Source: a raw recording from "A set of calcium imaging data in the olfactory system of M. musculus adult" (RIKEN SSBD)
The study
The collection is in vivo two-photon GCaMP imaging at several stages of the mouse olfactory system, made to compare activity during nasal airflow (natural breathing, artificial sniffing or continuous flow) with activity during odors at several dilutions.

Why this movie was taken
It is one trial of many, the increased nasal airflow condition; the same series includes amyl acetate trials. It shows olfactory bulb glomeruli; that the signal comes from mitral/tufted cell dendrites is inferred. GCaMP variant, mouse line and airflow rates are not given. Artificial sniffing runs at one cycle per 0.6 s (inferred). Both panels show the same 473 x 24 µm strip (0.66 µm per pixel). Top: gray fluorescence, lightly smoothed. Bottom: dF/F against the mean of 36-41 s, blurred by 4 µm; black no change, red +30%, yellow +80%, white +150% or more, blue -25%, cyan -50%. 257 frames, 0.109 s apart, each the mean of 3 scans, cover 36.0-63.8 s of a 70 s recording. Stimulus times were not recorded; onset near 43 s is inferred from other trials, and the end is unknown. There is no breathing trace and no motion or bleaching correction, so tissue movement can mimic dF/F changes. The recording may be uneventful.

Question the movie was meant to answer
Does glomerular calcium signal change when nasal airflow is increased, and if so where, when and in which direction?

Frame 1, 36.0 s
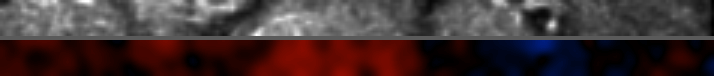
The glomeruli of the olfactory bulb are already fluctuating before the expected airflow increase. In each glomerulus, axons of sensory neurons expressing the same odorant receptor excite mitral and tufted cell dendrites, while periglomerular and short-axon cells inhibit within and between glomeruli. GCaMP brightens as calcium enters active processes, here probably mitral/tufted dendrites. The strip cuts through several patches of labelled neuropil separated by darker gaps, probably glomerular borders or vessels.

Work elsewhere shows that olfactory sensory neurons respond to mechanical stimuli as well as odor [PMC12506969], so airflow alone can drive glomeruli in time with breathing. The experiment asks whether stronger flow, expected near 43 s, raises or lowers this activity, and in which glomeruli.

At this moment a central domain about 110 µm wide, the size of one large glomerulus, sits about 13% above its baseline mean. The neuropil at the far end and in the patch next to it is 5-8% above, while that across the neighbouring dark gap is near its mean, dipping about 5% around a small dark profile. Because this frame belongs to the baseline, these are probably spontaneous or sniff-linked fluctuations rather than a response. The dip lies beside sharp-edged structure, so slight tissue movement could produce it; one frame cannot separate that from inhibition.

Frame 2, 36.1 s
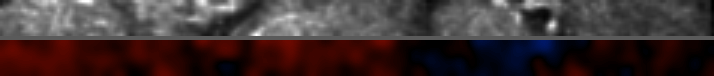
The glomeruli are still in their baseline state. Over 0.11 s the central glomerulus-sized domain loses about half of its elevation, from about 13% to 7% above its mean, while neuropil at the far end, on the other side of the central domain from the dark profile, rises slightly, from about 5% to 8%. The neuropil beyond the gap stays within a few percent of its mean.

The interval spans less than a fifth of a 0.6 s sniff cycle. The central step is small but larger than the frame-to-frame noise of a whole domain, about 1-2%, so calcium clearing from mitral/tufted dendrites between sniffs is the likelier reading. Slight focal movement could add to it, although fine structure holds its sideways position. The opposite step at the far end hints that the domains are not exactly in phase, but two frames cannot show a rhythm. The small dip around the dark profile still cannot be assigned to inhibition.

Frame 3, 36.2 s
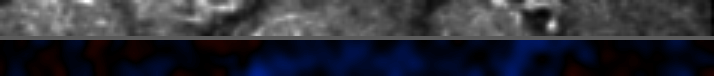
Glomerular signal falls together in several patches during baseline, well before the expected airflow increase. The central domain passes from about 7% above its mean to about 4% below, and the far-end neuropil and the patch next to it return from about 8% above to about their means. The neuropil around the dark profile was already slightly low and barely changes, so the fall is not uniform.

A shared inhalation rhythm could produce this: between sniffs, receptor input pauses and calcium leaves the dendrites, probably mitral/tufted, of many glomeruli at once. The central domain began falling one frame earlier and has gone further, so it may lead the others. Its loss of about 17 points over 0.2 s is quick but not too fast for a GCaMP signal leaving a brief peak. Sideways shift is minimal, but slight focal movement with breathing or pulse could contribute. A repeat every 0.6 s would support sniff coupling, though breathing movement could follow the same rhythm.

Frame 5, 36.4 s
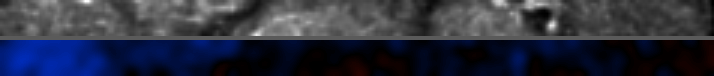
Neighbouring glomerulus-sized domains now move out of step, still in baseline. The central domain deepens to about 11% below its mean at 36.3 s, then returns to about its mean by 36.4 s. The far-end neuropil, already falling, reaches about 10% below as the central domain hits its low, and keeps falling to about 14% below as the centre recovers. The neuropil around the dark profile drifts back toward its mean.

At its lowest, the central dip stops near the dark gaps on either side, as expected if separate glomeruli have their own timing. In other work, mitral and tufted cells lock to different parts of the sniff cycle even without odor [PMC7378796], through receptor input and local inhibition. Fresh inhalation-driven input could explain the quick central recovery, but one swing does not show a rhythm. Structures hold their sideways position, though uneven focal movement remains possible.

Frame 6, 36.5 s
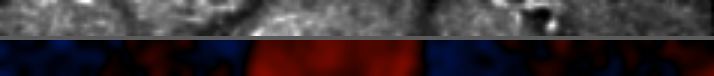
The central glomerulus has become active again, probably through a fresh burst of calcium entry into its mitral/tufted dendrites. It climbs from about its mean to about 11% above it, completing a rise of about 0.2 s from its low at 36.3 s. The elevation fills the domain almost evenly and stops at the dark gaps on both sides, while the neuropil just beyond one gap stays slightly low. This fits input shared within one glomerulus better than general brightening, though uneven focal movement is not excluded.

The domain was similarly high at 36.0 s, about 0.55 s ago, close to one 0.6 s sniff cycle. One return hints at sniff coupling but does not establish it. The far-end neuropil recovers from its low to near its mean, about one frame behind the centre, as if following a later phase.

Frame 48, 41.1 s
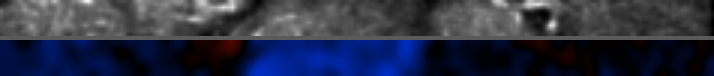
The glomeruli are still in the same rhythmic baseline state, now just before the expected airflow increase. The swing has continued throughout the interval with a period of 0.60 s, the inferred sniff cycle, so sniff coupling is now well supported. The central glomerulus is low at 41.1 s where it was high at 36.5 s, but this is only a different phase. In the latest cycle it climbs from about 12% below its mean at 40.6 s to about 10% above at 40.8 s, then falls over about 0.3 s. A quick rise and slower fall suit inhalation-driven calcium entry into dendrites, probably mitral/tufted, followed by clearance.

The far-end neuropil again follows, peaking at 40.9 s, and the patch between it and the centre swings more weakly with almost the same delay. Across the baseline the far end lags the centre by about 0.1 s. Neuropil near the dark profile varies only weakly. This stable lag supports glomerulus-specific sniff phases, set by receptor input and local inhibition. Uneven breathing movement remains possible, though structures hold their sideways position to within about half a micrometre.

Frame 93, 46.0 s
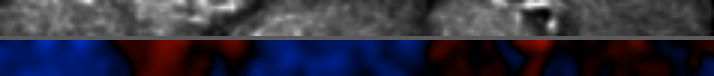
Several glomerular domains have responded abruptly at the expected time of the airflow increase, and by now most of that response has decayed. It begins between 43.1 and 43.2 s. A patch about 40 µm wide between the far-end and central domains, perhaps one glomerulus cut off-centre, rises within 0.3 s from its baseline swing to about 64% above its mean. The far end peaks near 30% and the neuropil beyond the dark profile near 13%. The central domain gains little, its cycle average rising only about 4%, and the neuropil between the central gap and the dark profile dips about 4%.

The 0.6 s rhythm continues on top of the rise. In the patch, successive peaks fall from about 64% to 31% by 45.7 s, and troughs from about 34% to 9%. The far end is back to its baseline range by about 46 s. The order of phases is unchanged: the patch and far end still follow the centre by about 0.1 s.

Stronger flow probably drives this through pressure-sensitive receptor neurons, though it could also carry more background odor. The raised troughs suggest calcium accumulates across early sniffs in dendrites, probably mitral/tufted; the decay suggests adaptation or recruited inhibition. Structures shift sideways by less than half a micrometre, with no step at onset, so displacement is an unlikely cause, although a focal change is harder to exclude.

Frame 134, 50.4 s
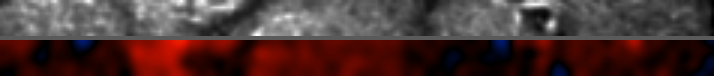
The patch between the far-end and central domains keeps a reduced response about 7 s after the onset, now mainly as larger sniff-locked swings. Its peaks slip from about 31% above its mean at 46.3 s to 22-25% at 48.2-49.3 s, return to about 30% at 49.9 s, and its lows fall to within a few percent of the mean. By 50.4 s it is back at about 20%. Having lost about half of its initial peak, the glomerulus has clearly adapted, yet each sniff still brings more calcium than in baseline into its dendrites, probably mitral/tufted.

The response has narrowed. The far end is back to swings of about 10-14% around a mean no higher than in baseline, and the central domain swings about 12% either way as before. Only the neuropil beyond the dark profile also stays slightly raised, by about 3%. The centre still leads the patch and far end by about 0.1 s. In other work stronger nasal flow raises response amplitude in several glomeruli without shifting their phase [PMC12506969], which fits the patch. A brief 10% rise in the neuropil between the central gap and the dark profile at 48.5 s does not follow the sniff rhythm; spontaneous activity or slight focal movement could explain it.

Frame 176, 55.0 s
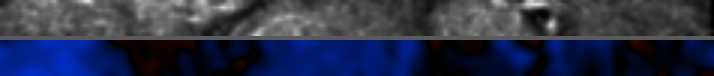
The patch between the far-end and central domains has settled to a weak, steady response roughly 12 s after the onset, while the sniff-locked rhythm continues. Its peaks drop to about 12-14% above its mean near 52 s and then hold at 15-18%; in the last cycle it swings from about its mean at 54.5 s to 18% above at 54.8 s and back near its mean by 55.0 s. Averaged over a sniff it stays about 8% raised. Each sniff therefore still brings extra calcium into its dendrites, probably mitral/tufted, but less of it. A fast early decline toward a plateau fits receptor adaptation or growing local inhibition better than the end of the airflow step, which should be abrupt. For odors, glomerular adaptation has been traced largely to the receptor neurons [PMC4585128].

The central domain keeps its swing, about 10% up and 13-15% down, arguing against uniform bleaching. It peaks at 54.6 s, and the far end and patch follow together about 0.1 s later. The far end has slid about 5% below its baseline mean, with lows near 15%, so inhibition, adaptation or focal drift there is possible. Steady paired rises and dips beside the dark profile fit the slight sideways displacement of the tissue, about 0.3 µm.

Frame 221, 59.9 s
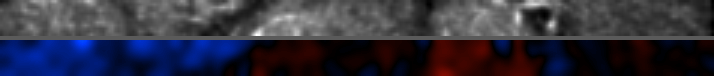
The response ends in an abrupt drop shared by several glomeruli, probably because the airflow step stops. From about 55.1 s the far end, the central domain and the patch between them sink together within about 1 s, each still swinging with the sniff. Averaged over a sniff, the far end goes from about 5% to 19% below its mean, the centre from near its mean to 10% below, and the patch from about 8% above to 7% below, then 12-13% below by 57-58 s. The neuropil beyond the dark profile loses only a few percent. The same field reverses its responses at nearly the same moment in the amyl acetate trial, which supports a stimulus offset.

The undershoot then recovers unevenly: the far end is back to about 8% below by 59.7 s, the centre to about 6% below, but the patch stays near 10% below. Loss of drive in adapted receptor neurons, lingering inhibition or a pause in mitral/tufted firing could explain this. Odor offset is also known to evoke mitral/tufted activity of opposite sign to the response [PMC13066794]. No sideways jump occurs at the drop, though slow focal drift could add to the lasting deficit.

Neuropil between the central gap and the dark profile rises to about 6-8% at 59.6-59.9 s while the centre passes through a low. It climbs through the whole sniff, so this is weak evidence of alternating inhibition. The far end still follows the centre by about 0.1 s.

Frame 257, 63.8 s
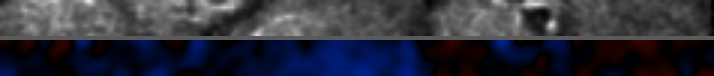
The glomeruli end the movie in a sniff-locked rhythm, slowly recovering from the drop, and the patch between the far-end and central domains shows no return of its airflow-period gain. Averaged over a sniff, that patch moves from about 10% below its mean at 60-61.5 s to about 5% below by 63.3 s, while the far end and centre sit roughly 4-5% below at the end. In the last full cycle the central domain climbs from about 13-14% below at 63.3-63.4 s to about 6% above at 63.6 s, then falls again by 63.8 s. The far end still follows by about 0.1 s, so rhythmic input and phase order persist, probably in mitral/tufted dendrites.

Neuropil between the central gap and the dark profile rises briefly to about 10% at 60.2, 62.2 and 63.3 s and is flat between 60.8 and 61.8 s while the centre keeps swinging. Some rises fall on central lows, but the neuropil does not follow every sniff, so regular alternating inhibition is unlikely; spontaneous activity or small focal movements are as likely.

Overall, the trial shows a temporary rise in several domains at the expected airflow onset, strongest and longest in one patch, followed by an undershoot. Unrecorded stimulus timing and a single trial still prevent firm attribution.

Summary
In each glomerulus, receptor axons excite mitral/tufted dendrites while local interneurons inhibit; GCaMP, probably in those dendrites, reports calcium. From 36 to 43 s the central glomerulus swings about 10-13% around its mean every 0.60 s, the inferred sniff cycle. The far end, and more weakly the patch between them, follow about 0.1 s later.

Between 43.1 and 43.2 s several domains rise together. The patch, about 40 µm wide, reaches about 64% above its mean, the far end about 30% and the neuropil beyond the dark profile about 13%, while the central cycle average gains only about 4%. The far end returns to baseline within about 3 s. The patch decays with a time constant near 2 s to a plateau about 8% raised, with peaks of 15-30% from 48 to 55 s. From about 55.1 s the far end, centre and patch drop together, to cycle averages of about 19, 10 and 13% below their means, then recover slowly and incompletely by 63.8 s. The sniff rhythm and its phase order persist throughout.

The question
Yes: glomerular calcium changes at the expected airflow onset, mainly upward, strongly and lastingly in one patch, briefly at the far end, weakly beyond the dark profile and barely in the central domain. Neuropil between the central gap and the dark profile dips about 4%. The end, near 55.1 s, is followed by an undershoot in the far end, centre and patch.

The amyl acetate trial of the same field changes at nearly the same two times but differently: the far end falls by about 30% and rebounds at offset, and the patch falls by about 10%. This supports a stimulus window of about 12 s and shows that the patch's rise is not a fixed artefact of stimulus onset. Structures shift sideways by less than half a micrometre, with no step at either time, so movement is an unlikely cause, though focal change cannot be measured here. Airflow is the likely cause, not a proven one: its timing is unrecorded, this is one trial, and stronger flow could also bring more background odor.

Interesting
1. The patch responds, adapts, then undershoots, and the undershoot spreads to the centre, which had hardly responded. Receptor adaptation, presynaptic inhibition or release of opposite-signed offset activity, known after odors [PMC13066794], could produce this. I am fairly sure of the time course but unsure of its cause. Recording airflow, imaging receptor axons and dendrites together, and blocking GABA-B receptors would test it.

2. Stronger flow leaves the phase order alone: the far end lags the centre by 96-104 ms before, during and after the response. In the amyl acetate trial the same lag grows from about 0.10 to 0.28 s. This fits reports that airflow changes amplitude while odor shifts phase [PMC12506969], and makes a shared breathing movement an unlikely source of the lag. My confidence is moderate, with one trial of each kind. Repeated trials at several flow rates, with a respiration trace, would test it.

3. Neuropil between the central gap and the dark profile rises by up to about 10% in brief episodes and is not steadily sniff-locked. Spontaneous activity or small focal movements are possible, and confidence in either is low. Motion-corrected volume imaging with a calcium-insensitive reference label would separate them.

